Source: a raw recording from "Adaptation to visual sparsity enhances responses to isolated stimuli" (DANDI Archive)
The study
The authors image genetically targeted neurons of the motion-vision pathways in the optic lobe of living, head-fixed flies while the fly views light and dark patterns. They ask how these neurons adapt to stimulus sparsity, that is, whether contrast changes are rare and isolated or dense. The optic lobe is built of repeating columns, neighbouring columns serving neighbouring points of the visual field.

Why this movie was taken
It is one of many recordings made to measure visual responses of identified cell types; nobody chose it for what it shows. Mi1 neurons (ON-pathway medulla cells) express GCaMP6f (brighter = more calcium; UAS-GC6f; R19F01) in a female, 2-7 days old. One two-photon plane. Top: fluorescence. Bottom: change from each pixel's clip median (grey none, white brighter, black dimmer). First minute of 10 min; 168 frames, each averaging 3 raw frames, about 0.36 s apart (rate inferred). Background subtracted and images smoothed; no bleaching correction. Large alignment jumps were undone in 12 raw frames; any remaining whole-image jumps are not neural activity. Speckle is photon noise. Stimuli, their times and the scale are not recorded.

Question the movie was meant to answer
Does Mi1 calcium change while the fly views visual stimuli, and if so where, when and in which direction?

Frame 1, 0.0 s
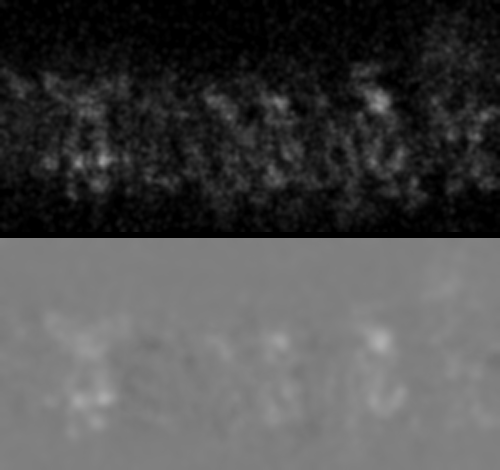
Mi1 neurons are columnar cells of the medulla, about one per column, so a row of them samples a row of neighbouring points in visual space. From other work, light reduces glutamate release from lamina neuron L1. Because glutamate inhibits Mi1, this frees Mi1 to depolarise, and its calcium rises with brightening. Mi1 then excites T4, the first direction-selective ON cells. Its neurite runs down the column and arborises at set depths, chiefly layers M1, M5 and M9-10. GCaMP6f reports calcium in these arbors, and the experiment probes how light and dark patterns, sparse or dense, drive them.

At the start, calcium is uneven across the columns. Three narrow groups of processes, well separated along the row, already sit above their own clip median, while the neuropil between them stays near it. In each, the rise appears at two depths, in an upper arbor and a lower cluster of varicosities with fainter neurite between, as expected if whole Mi1 cells are active; which layers these are is my guess, perhaps M1 and M5. Local light increments could explain this patchiness, but the stimulus is unknown, and bleaching could also raise early values in the brightest arbors. One frame cannot tell whether calcium is rising or falling.

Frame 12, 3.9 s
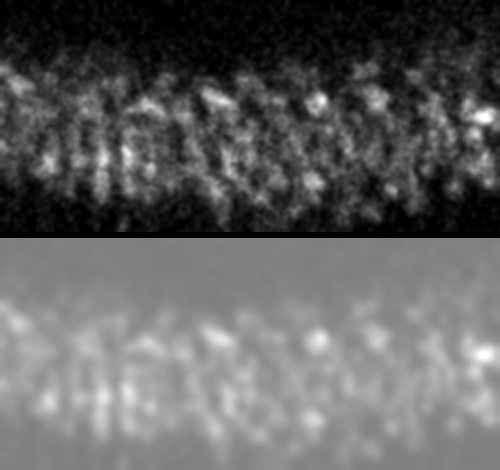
Mi1 cells across nearly the whole row have now raised their calcium together, after several seconds in which only scattered columns were active. Early on, activity was local: two of the first three groups faded within about 1 s, the third, toward one end, lasted nearly 2 s, and meanwhile one column lit along its neurite from upper arbor to lower terminals. By 2.5 s the row was almost quiet, and at 3.2 s mainly the opposite end was active. That end also led the shared rise by about 0.3 s; by 3.9 s all columns had joined, in both arbor depths.

The quick fall and larger return weaken bleaching as the cause of the early bright spots. The local episodes could reflect small, separate light increments or spontaneous activity. The shared rise is probably a brightening over much of the visual field, with L1 releasing less glutamate onto many Mi1 cells at once. A focus shift seems unlikely, since established arbors brighten in place, but the stimulus is unrecorded.

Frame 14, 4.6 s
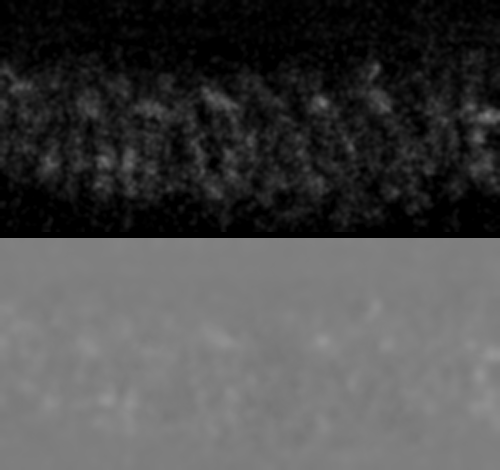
The Mi1 cells let their shared calcium rise collapse about as quickly as it appeared. Well over half of the excess is gone within about 0.4 s, and by 4.6 s most columns are back near their median, with no clear dip below it. Upper and lower arbors fade together along the whole row, so the cells are probably repolarising as units, while pumps and exchangers clear the calcium. The arbors that peaked highest keep a faint excess, as expected if each decays roughly in proportion to its peak.

The drive on Mi1 was therefore brief, but two causes fit. The light may have dimmed again, restoring glutamate release from L1, or it may have stayed on while the response faded; in other work Mi1 responds rather transiently to a sustained light step. GCaMP6f's own decay also takes a few tenths of a second, so calcium may have fallen faster still. Most arbors dim in place, which again argues against a focus shift.

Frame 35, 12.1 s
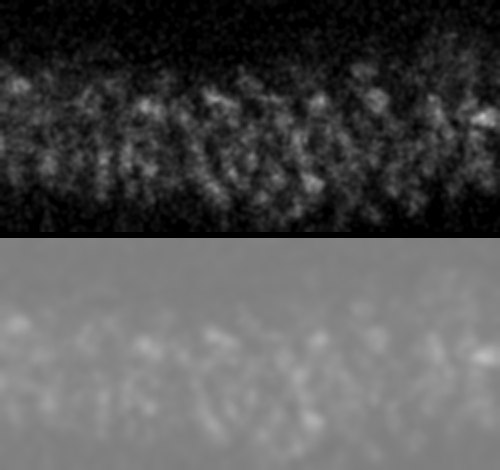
The Mi1 cells settle into a regular beat. After the shared rise at 3.9 s, calcium surges along the whole row again at about 5.7, 7.8, 9.9 and 11.7 s, roughly every 2.0 s. Each surge builds within 0.4–0.7 s and loses about half its height in the next 0.4 s. Between surges both arbor depths dip below median. At 12.1 s the latest surge is already falling.

Most columns rise and peak within about 0.1 s of each other, so a repeated wide-field flash is likely: each brightening lowers L1 glutamate, each darkening restores it. Two other flies of this study beat at the same interval at nearly the same clip times, so a shared visual stimulus explains this better than a spontaneous rhythm. The lows may simply be rest, because frequent activity lifts the median.

Two groups, in and beyond mid-row, outlast their neighbours at 6.0 s, so drive is not perfectly uniform. The pulses after the first are about a third smaller. That could be rapid adaptation or a weaker stimulus; one of the other flies shows a similar drop and one does not.

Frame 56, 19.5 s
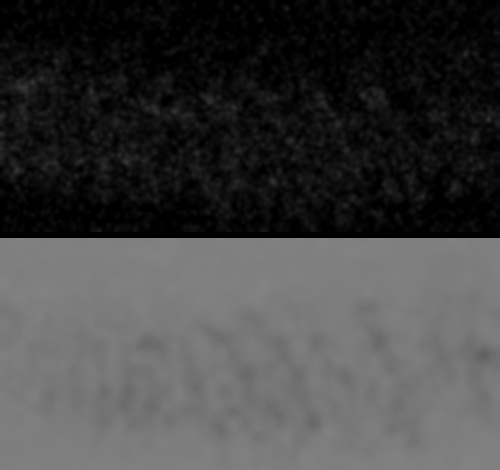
The Mi1 cells give two more beats of the same rhythm, at 13.8 and 16.0 s, then drop into their lowest and longest quiet state so far. Both beats involve the whole row at both arbor depths, and the one at 13.8 s is slightly stronger than that at 11.7 s, so the pulses do not decline steadily. At 14.6 s columns from mid-row to one end keep their excess longest while the other end is back to median: unequal decay rather than staggered recruitment. At 15.6–16.0 s one mid-row cell is bright from its neurite into its lower terminals.

By 17.0 s both depths are below median, and at 18.5 and 19.5 s the signal is down to about half its median. Tissue movement or misalignment blurs the arbors from about 16.3 to 17.8 s, so single cells cannot be followed through the fall. The deficit then follows the arbors that were most active, in their old places, so lost calcium is likelier than lost focus. Probably the flashes stopped in darkness, and L1 glutamate holds Mi1 down. The median itself clearly includes activity, so "below median" may be close to rest.

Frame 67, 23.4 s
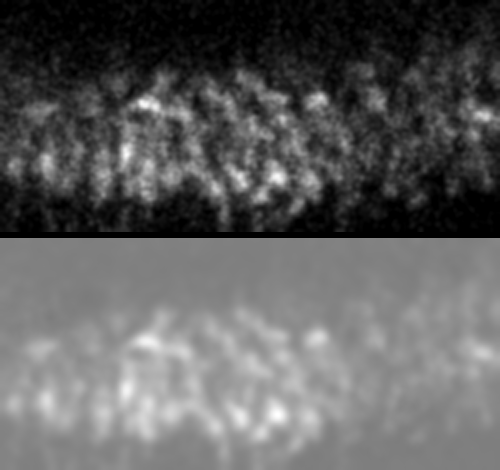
The Mi1 cells stay quiet for about three more seconds, then raise their calcium steeply within about 0.7 s. Through 22.7 s both arbor depths remain slightly below median with only small flickers, so the low state begun by 17.0 s lasts nearly six seconds. It deepens no further, as expected of cells resting near a floor.

At 23.4 s the upper arbors, the neurites and the lower varicosities are active together, and thin processes continue below the lower arbors, probably toward M9-10, where Mi1 contacts T4. Several arbors that showed the deficit now light up in the same places, strengthening the view that calcium, not focus, was lost.

Probably a broad brightening cut L1 glutamate release and freed Mi1 to depolarise. The rise is strongest from mid-row to one end and weaker toward the other, apart from one bright upper arbor, so light or labelling may be uneven. Long quiet could also have let the cells recover from adaptation, but without stimulus times a stronger light step explains it equally well.

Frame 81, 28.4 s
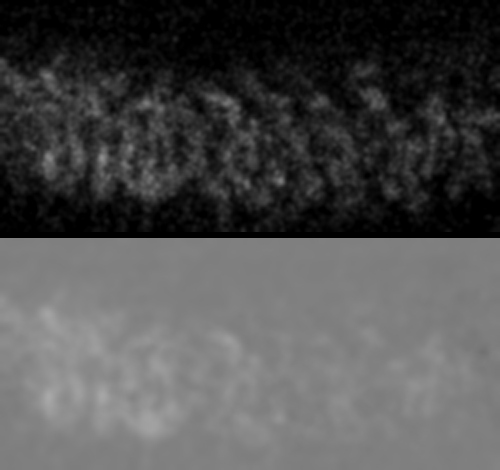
The Mi1 cells hold their calcium above median for about five seconds, first as a shared plateau and then as a wave. By 24.1 s the end of the row that lagged at 23.4 s has joined in, at both arbor depths, so its weakness then reflected timing or local light rather than poor labelling, which I had left open. The row peaks near 24.5 s and loses about half its height by 25.9 s.

Activity then strengthens at the lagging end, peaking there near 26.5 s, passes mid-row near 27.0 s and reaches the parallel neurites of the leading end by about 27.6 s, crossing the row in about 1.1 s. The outermost leading columns brighten separately at 26.6 s, with a quieter group between. Calcium then collapses, leaving a faint excess at the leading end, which was reached last.

This ordered handover argues against a uniform flash or a whole-body state. A bright edge or bar probably crossed the visual field, releasing successive columns from L1 glutamate; two other flies show an ordered wave at nearly the same time. The second rise at the lagging end slightly exceeds the first, so adaptation is not evident there.

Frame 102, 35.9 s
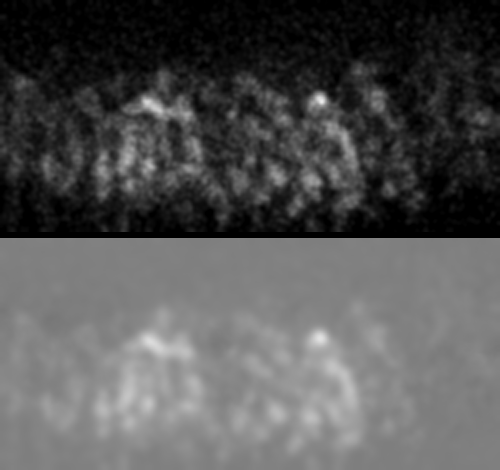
The Mi1 cells fall into a second long quiet state, then return column by column rather than as a row. By 29.8 s calcium is below median at both arbor depths, and it stays low to about 32 s, resembling the earlier floor. At 32.7–33.0 s one column toward the leading end flickers faintly.

At 34.1 s a mid-row group becomes active from its neurites to its cluster of lower varicosities and stays so for about 1 s, with a weaker group nearer the leading end beside it from 34.4 s. By 35.5 s the mid-row group has ebbed. By 35.9 s the group nearer the leading end is strong from upper arbor to lower varicosities, the mid-row group has risen again, and a column on its other side lights along its whole neurite. The far, previously lagging end stays near median.

Such selective, whole-depth activation probably reflects local light increments reducing L1 inhibition in some columns only. The active arbors now stand further above median than at 28.4 s. That could reflect recovery during quiet, or simply stronger local contrast.

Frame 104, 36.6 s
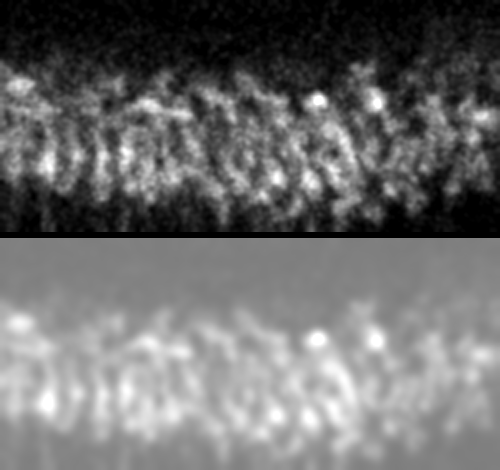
The Mi1 cells turn their column-by-column activity into a row-wide calcium rise within about 0.7 s, in two steps. By 36.2 s the quiet columns at the leading end and between the active groups have joined, at both arbor depths, while the lagging end has risen only slightly. By 36.6 s that end is clearly active too, including a bright upper arbor beside the mid-row column, and faint processes continue below the lower arbors.

The upper arbor that was brightest near the leading end at 35.9 s gains about a third, while its neighbours toward mid-row roughly triple. Such unequal change in arbors that stay in place fits neural recruitment better than a focus shift. The earliest cells are still climbing, though more slowly than the latecomers.

Probably light increments reached more columns in turn, each releasing its Mi1 cell from L1 glutamate. One broad brightening, weaker or later at the lagging end, also fits. After this recent activity the row still responds strongly, so no lasting adaptation is evident.

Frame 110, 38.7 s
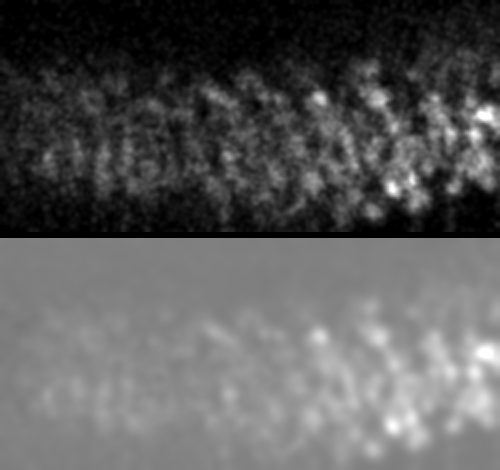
The Mi1 cells now pass a calcium peak along the row, from the leading to the lagging end, in about 1.1 s. Shared activity persists through 36.9 s and eases slightly at 37.3 s. At 37.6 s several neighbouring columns near the leading end rise again, with bright parallel neurites. By 38.0 s they are fading while columns nearer mid-row peak at both depths; at 38.3 s the strongest activity lies beyond mid-row. By 38.7 s the lagging end dominates at both depths, and the leading end is almost back to median.

This handover runs opposite to the one at 26.5–27.6 s and takes about as long, so activity does not simply spread along the row in one fixed direction. A bright edge or bar moving the other way across visual space would release successive Mi1 cells from L1 glutamate in this order, and such timed neighbouring inputs are what T4 would use to compute direction. Sequential local flashes also fit; a tilting focal plane seems less likely, as the same arbors brighten and fade in place. The recruitment at 36.2–36.6 s was not an earlier sweep, because mid-row groups led it.

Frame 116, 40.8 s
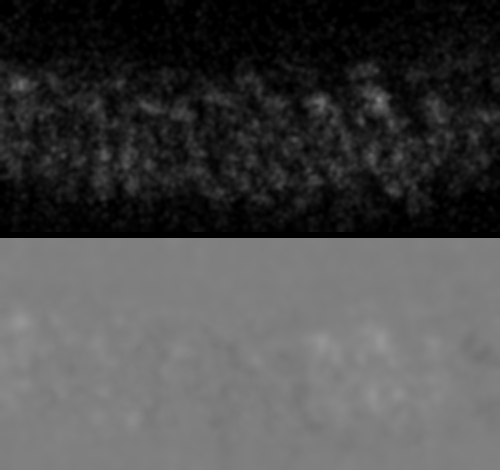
The Mi1 cells finish the sweep, pause, then give one more row-wide calcium pulse lasting about a second. The lagging end loses about half of its excess by 39.1 s and is close to median at 39.4 s. Within the next 0.4 s both arbor depths rise along the row, strongest in a few leading-end and mid-row columns. By 40.1 s one leading-end column has begun to fade at its lower varicosity, while upper arbors beyond mid-row and at the outermost leading edge still climb. By 40.8 s only a faint excess remains in those late upper arbors.

A new brightening, reaching columns slightly out of step, probably lifted L1 inhibition again. The pulse has about the size and duration of the regular beats at 5.7–16.0 s and no ordered handover, so a brief wide-field flash is plausible. The outermost lagging columns, brightest at 38.7 s, respond only modestly, from weaker local light or brief adaptation. Beyond mid-row, upper arbors and lower varicosities both stay well below their sweep peaks, so the pulse gives no sign that one depth is regulated separately.

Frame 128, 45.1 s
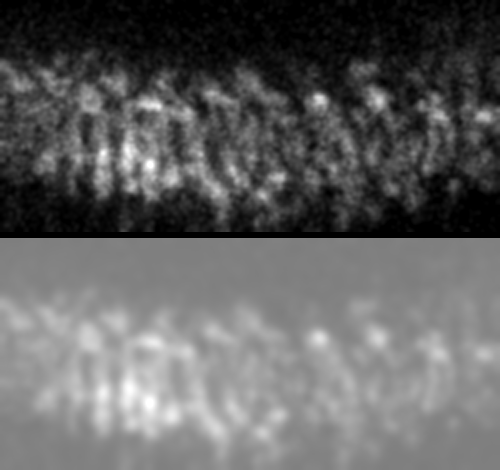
The Mi1 cells settle into a third long quiet state of about three seconds, then raise their calcium steeply, starting from the leading end. By 41.5 s the last active arbors have ebbed and most columns lie slightly below median, where they stay through 43.7 s without sinking much further, again as expected near a floor. At 44.4 s neurites near the leading end creep up slightly, while mid-row and lagging arbors remain low. At 44.7 s the leading columns are clearly active, mid-row columns less so, and the outermost lagging cells barely. By 45.1 s the outermost leading columns are already near their peak and the strongest activity lies in the next group of neurites and lower varicosities, while the lagging end is still climbing.

This gradient of timing suggests that a bright edge or bar is entering from the leading side, releasing those Mi1 cells from L1 glutamate first; a broad brightening with uneven delay is still possible. Toward the lagging end, upper arbors outshine the lower varicosities for now, perhaps because an oblique plane cuts different cells at the two depths. The strong response after rest fits recovery from adaptation, or just a stronger stimulus.

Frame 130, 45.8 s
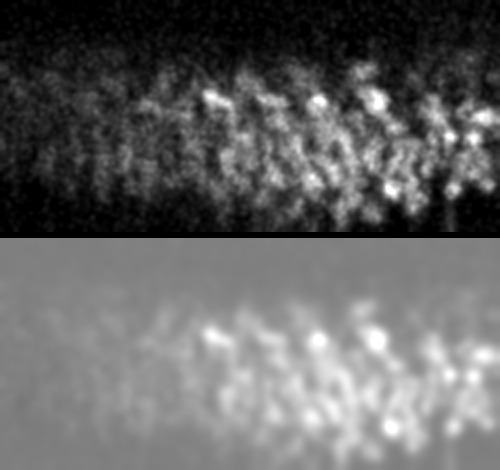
The Mi1 cells carry this rise along the row as a clear calcium wave, in the same direction as the sweep at 37.6–38.7 s and opposite to that at 26.5–27.6 s. The leading-end neurites and varicosities, strongest at 45.1 s, have already begun to fade by 45.4 s as mid-row columns peak at both arbor depths. By 45.8 s activity is strongest beyond mid-row, the outermost lagging columns are still climbing, and the outermost leading columns are back to about median. The front takes about 0.9 s from the outermost leading columns to those beyond mid-row, close to the pace of the earlier sweeps.

A bright edge or bar is probably freeing successive Mi1 cells from L1 glutamate, though sequential local flashes still fit. The repeat at a similar pace makes chance ordering less likely.

Beyond mid-row, lower varicosities now outshine the upper arbors, so their earlier weakness was a matter of timing, not a lasting difference between depths. A thin process is visible below the outermost lagging varicosities, probably continuing toward M9-10.

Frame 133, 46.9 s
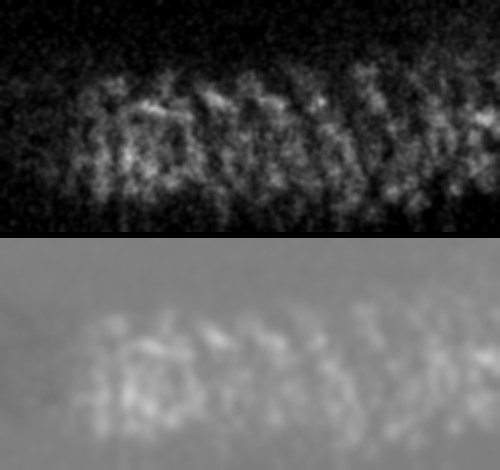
The Mi1 cells finish the sweep as it reaches the outermost lagging columns, about 1.1 s after the outermost leading ones, and before those last columns have decayed a leading-end group starts a new, weaker calcium rise. At 46.2 s mid-row columns have lost about half of their excess while the outermost lagging cells are at their peak, so the decay follows the order of arrival. Those cells then fade at both depths, an outermost upper arbor keeping its excess longest.

By 46.5 s a leading-end group, only slightly above median 0.4 s earlier, is active from upper arbors through parallel neurites to lower varicosities. It holds roughly that level at 46.9 s. Next to it, mid-row columns rise little or merely stop falling for a frame. The outermost leading columns instead stay just below median, giving the active group a fairly sharp border.

This border fits patterned light: probably a local brightening frees one group from L1 glutamate while its neighbours see darkness. A wider brightening, hidden elsewhere by the fading sweep, also fits. A further sweep may be starting, but no clear handover shows yet. The lower amplitude could reflect weaker contrast or adaptation after recent activity.

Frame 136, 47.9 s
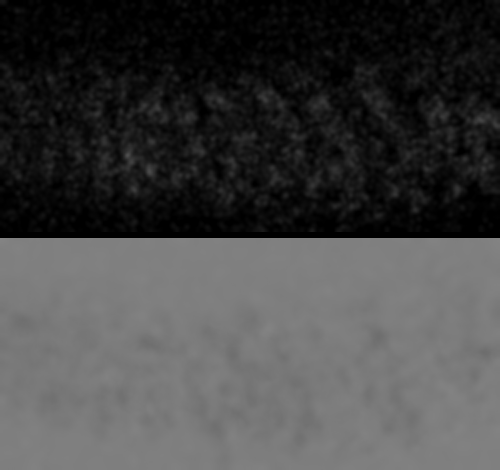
The Mi1 cells let the leading-end rise die without handing it on, and the whole row returns to quiet. By 47.2 s that group has lost roughly half its excess, with upper arbors, neurites and lower varicosities fading together. One process toward the lagging end holds its weaker excess slightly longer. By 47.6 s nearly all columns are at median, and by 47.9 s most sit slightly below it at both depths.

No mid-row or lagging peak follows, so the further sweep I considered did not develop; this was probably a brief brightening. Its end likely reflects renewed L1 glutamate release as light dimmed, or a transient response running down under steady light. Either way, calcium clearance and GCaMP6f's own decay shape the fall.

The outermost leading columns, already low, sink little further while their neighbours come down to join them, as expected near a resting floor. Several arbors remain faintly recognisable in place, which favours lost calcium over lost focus.

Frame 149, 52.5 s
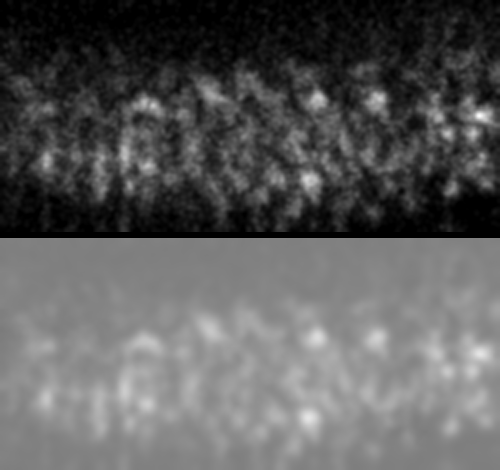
The Mi1 cells complete a fourth long quiet state, stir weakly at the leading end, then raise their calcium steeply along the whole row. Calcium sinks slightly further to 49.3 s, so most columns had not yet reached their floor at 47.9 s. From 49.7 s small rises appear in upper arbors of the outermost leading columns, then in a neighbouring group toward mid-row at 51.1 s, then mainly the outermost columns again at 51.8 s, while the lagging half stays below median. At 51.5 s the tissue jumps briefly and the lagging strip is alignment fill, so no response can be read there.

By 52.5 s both arbor depths are active along the row, including the outermost lagging cells. One column just beyond mid-row is bright in both its upper arbor and lower varicosity, whereas the outermost leading columns gain comparatively little.

The weak rises probably reflect local or low-contrast brightening, and the large one a broad release from L1 glutamate. A fast sweep could fit within 0.7 s, but no order is resolved. Strong responses in cells just rested fit recovery from adaptation, or simply a stronger stimulus.

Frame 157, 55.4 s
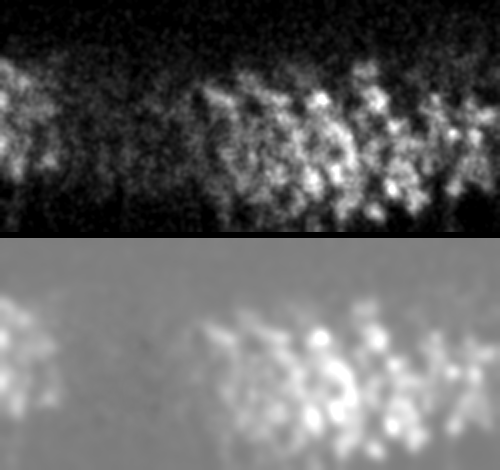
The Mi1 cells sustain their row-wide rise for about one and a half seconds, dip together, then start a new wave from the lagging end. Calcium reaches a plateau at both depths by 53.3 s and holds it to 54.0 s, the outermost leading columns catching up, and a mid-row process continues below its lower varicosity. No order emerges in this rise, so the fast sweep I considered looks less likely than a broad brightening.

By 54.7 s the whole row has lost about half its excess. At 55.0 s the lagging end climbs again while the leading half and mid-row keep falling. Within 0.4 s activity spreads back toward mid-row and peaks just beyond it as the outermost lagging cells ease. This is opposite to the last two sweeps but matches the direction of the one at 26.5–27.6 s. The outermost leading columns strengthen separately, leaving a sharply bordered quiet group between them, much as at 26.6 s.

A bright edge moving from the lagging side could explain this, with separate light at the leading edge; changing bright and dark patches also fit. Strong responses so soon after sustained activity argue against lasting adaptation.

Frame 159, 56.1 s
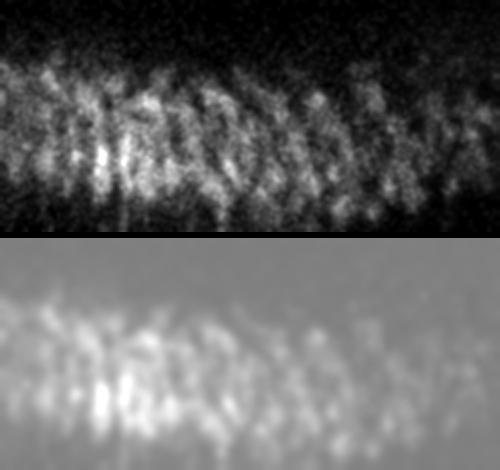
The Mi1 cells pass the wave on from the lagging toward the leading end, the direction also taken at 26.5–27.6 s and opposite to the two sweeps in between. From its peak just beyond mid-row, activity moves to mid-row columns by 55.7 s. By 56.1 s, about 1.1 s after it began, it is strongest in the leading-end group that was silent 0.7 s before, especially its neurites and lower varicosities, with a thin process continuing below. The outermost lagging cells fade first and are now close to median, while mid-row keeps a partial excess, as expected from calcium clearance and GCaMP6f decay.

This repeat strengthens the reversed-edge reading: light probably releases successive columns from L1 glutamate in the opposite order. Two waves each way, at similar pace, fit other work, in which Mi1 is not direction-selective and T4 extracts direction from the order. They also argue against a fixed spread along the row. The outermost leading columns, active beforehand, ease as the wave nears, perhaps after an earlier bright bar; sequential flashes still fit.

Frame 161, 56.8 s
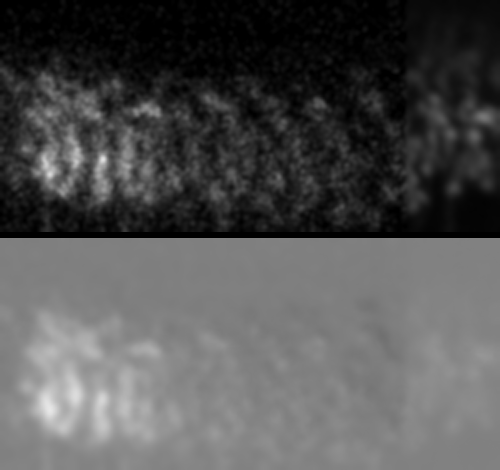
The Mi1 cells carry the reverse wave one step further toward the leading end, then let it decay. At 56.4 s the lower varicosities and neurites of two columns beyond the pair that led at 56.1 s reach their peak, so the wave has taken about 1.3 s to cross the row. Mid-row cells fall sharply at both depths, and by 56.8 s they are near median, dipping slightly below farther toward the lagging end. The last-recruited columns keep the largest excess, though they too have faded.

The outermost leading columns do not join, but drop to about median beside strongly active neighbours, as at 46.5 s. Probably the bright pattern ended there or a dark phase arrived; brief adaptation after their activity at 55.4 s also fits. Renewed L1 glutamate release or a transient response could explain the fading behind the front. The outermost lagging cells cannot be judged, because that strip appears to be alignment fill.

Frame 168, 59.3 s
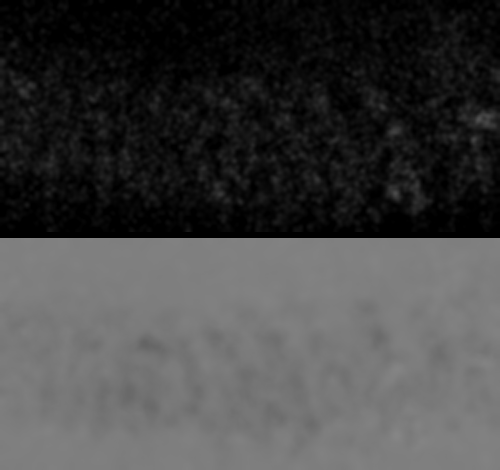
The Mi1 cells let the reverse wave die at the leading end and enter a fifth long quiet state along the whole row. The last-recruited columns lose roughly half their excess by 57.2 s and most of the rest by 57.5 s, with upper arbors, neurites and lower varicosities fading together. Four parallel neurites remain recognisable in place as they dim, favouring calcium clearance over lost focus. By 58.2 s nearly all columns are at or slightly below median, and they sink little further. The lagging strip, readable again from 57.5 s, is quiet too.

No new wave follows, so L1 glutamate is probably holding Mi1 near rest in a dark or unchanging field; a transient response that has run down also fits. The shallow deficit again follows arbors active earlier, such as the upper arbor next to the fading group. At 59.3 s a few lagging lower varicosities edge back to about median or just above, but this is near the noise and cannot yet be called a response.

